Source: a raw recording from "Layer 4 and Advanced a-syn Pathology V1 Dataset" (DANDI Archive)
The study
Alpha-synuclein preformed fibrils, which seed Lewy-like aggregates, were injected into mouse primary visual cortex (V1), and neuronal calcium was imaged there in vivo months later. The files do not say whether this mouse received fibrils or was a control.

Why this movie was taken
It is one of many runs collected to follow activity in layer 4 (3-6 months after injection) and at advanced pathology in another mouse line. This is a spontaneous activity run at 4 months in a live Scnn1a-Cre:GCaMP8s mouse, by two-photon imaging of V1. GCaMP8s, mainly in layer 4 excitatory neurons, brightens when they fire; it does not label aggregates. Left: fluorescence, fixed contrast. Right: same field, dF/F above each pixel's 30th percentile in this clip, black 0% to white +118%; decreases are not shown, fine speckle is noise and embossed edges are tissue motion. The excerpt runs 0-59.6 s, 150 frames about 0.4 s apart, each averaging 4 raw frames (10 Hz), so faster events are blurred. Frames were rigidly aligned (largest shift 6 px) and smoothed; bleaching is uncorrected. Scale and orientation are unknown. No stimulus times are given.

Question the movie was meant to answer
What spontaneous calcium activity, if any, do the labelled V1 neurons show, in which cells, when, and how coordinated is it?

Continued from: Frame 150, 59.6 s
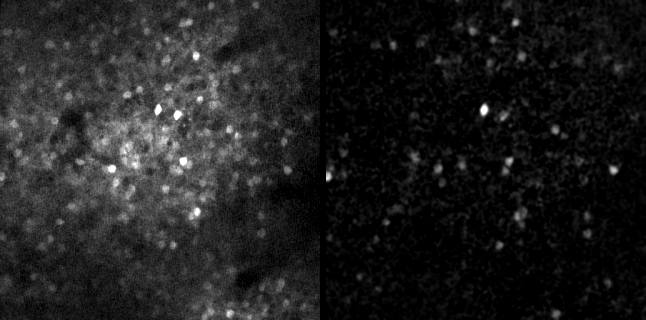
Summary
Layer 4 excitatory neurons combine thalamic and recurrent input, and GCaMP8s reports the calcium that enters as they spike. Over this minute activity involved a minority of cells, in two forms. The first was one prolonged recruitment. From about one soma in a hundred raised at 5 s, roughly a tenth were raised by 8.4 s, and this lasted to about 21 s. Cells joined and left it individually: an upper-left pair at 8.0 and again at 12.8 s, a group right of and below the centre by 10 s, and a slower lower-left row. The rest was smaller subsets, at 24-29, 30-35, 37-41 and 44-60 s. The central neuron dominated at 0-2.4 s, tapered by 5.2 s, was strong again from about 8.4 to 17.6 s, fell silent by 27 s, and returned after 48 s to peak near 56.5 s. A neuron above the centre fired anew at 59.6 s. Diffuse signal rose and fell repeatedly, but many somata outlasted it. Loosely shared thalamic or recurrent drive, with each cell responding at its own threshold, probably explains this pattern.

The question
The movie answers much of it. It shows clear spontaneous somatic activity in scattered neurons, and the active set changes almost completely between 8-21 s and the later half. Coordination is partial. Among 76 active cells, up to 31 are raised at once near 15 s, more than random time shifts of the same traces give (95% limit 24). Abrupt joint onsets are small: four cells at 25.2 s and four at 37.2 s, just above the chance limit of three, and three at 8.0 s. The surges at 44.8-45.2 s are staggered. Few somata dim while the 8-21 s population is raised, which argues against a simple change of focal plane, though slow focus drift cannot be excluded. The field-wide diffuse rises (1.6, 6.4, 21.6 s) are ambiguous: dim and bright tissue change in similar proportion, so neuropil calcium, focus and a common brightness change cannot be separated. Spike rates are not measured, and cells active for most of the clip could be hidden by their own raised baseline. Treatment status is unknown, so nothing here bears on alpha-synuclein pathology.

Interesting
1. Some neurons stay active for many seconds and taper slowly, notably the central neuron (8.4-17.6 s) and the left soma of the touching pair (about 44-56 s). In mouse V1, jGCaMP8s halves within a few tenths of a second after a visual stimulus ends [PMC10060165], so continued firing is likelier than slow indicator decay, although slow calcium clearance is not excluded. Confidence in the prolonged signal is high, in its cause moderate. Faster imaging with targeted electrophysiology would test it.

2. Neighbours do not form fixed partnerships. The upper-left pair rises together at 8.0 and 12.8 s (correlation 0.59 over the clip), yet at 38 s its lower member fires with a different neighbour while its former partner is silent. Conversely, a neuron above the centre and a right-hand neuron, well apart, share much of their time course (0.85). Selective shared input could explain this. Confidence is moderate, because events are few. Neuropil-corrected correlations over longer runs, then paired recordings, would test it.

3. Several somata, such as the bright one left of and below the centre, look bright in most frames yet change little, whereas the equally bright cell above the centre is strongly active at 8-16 s. Brightness alone therefore does not mark a silent cell. The stable ones may express more indicator or hold high resting calcium; confidence in either is low. A calcium-insensitive reference fluorophore or lifetime imaging of a calcium indicator, with post hoc aggregate staining, could tell them apart.

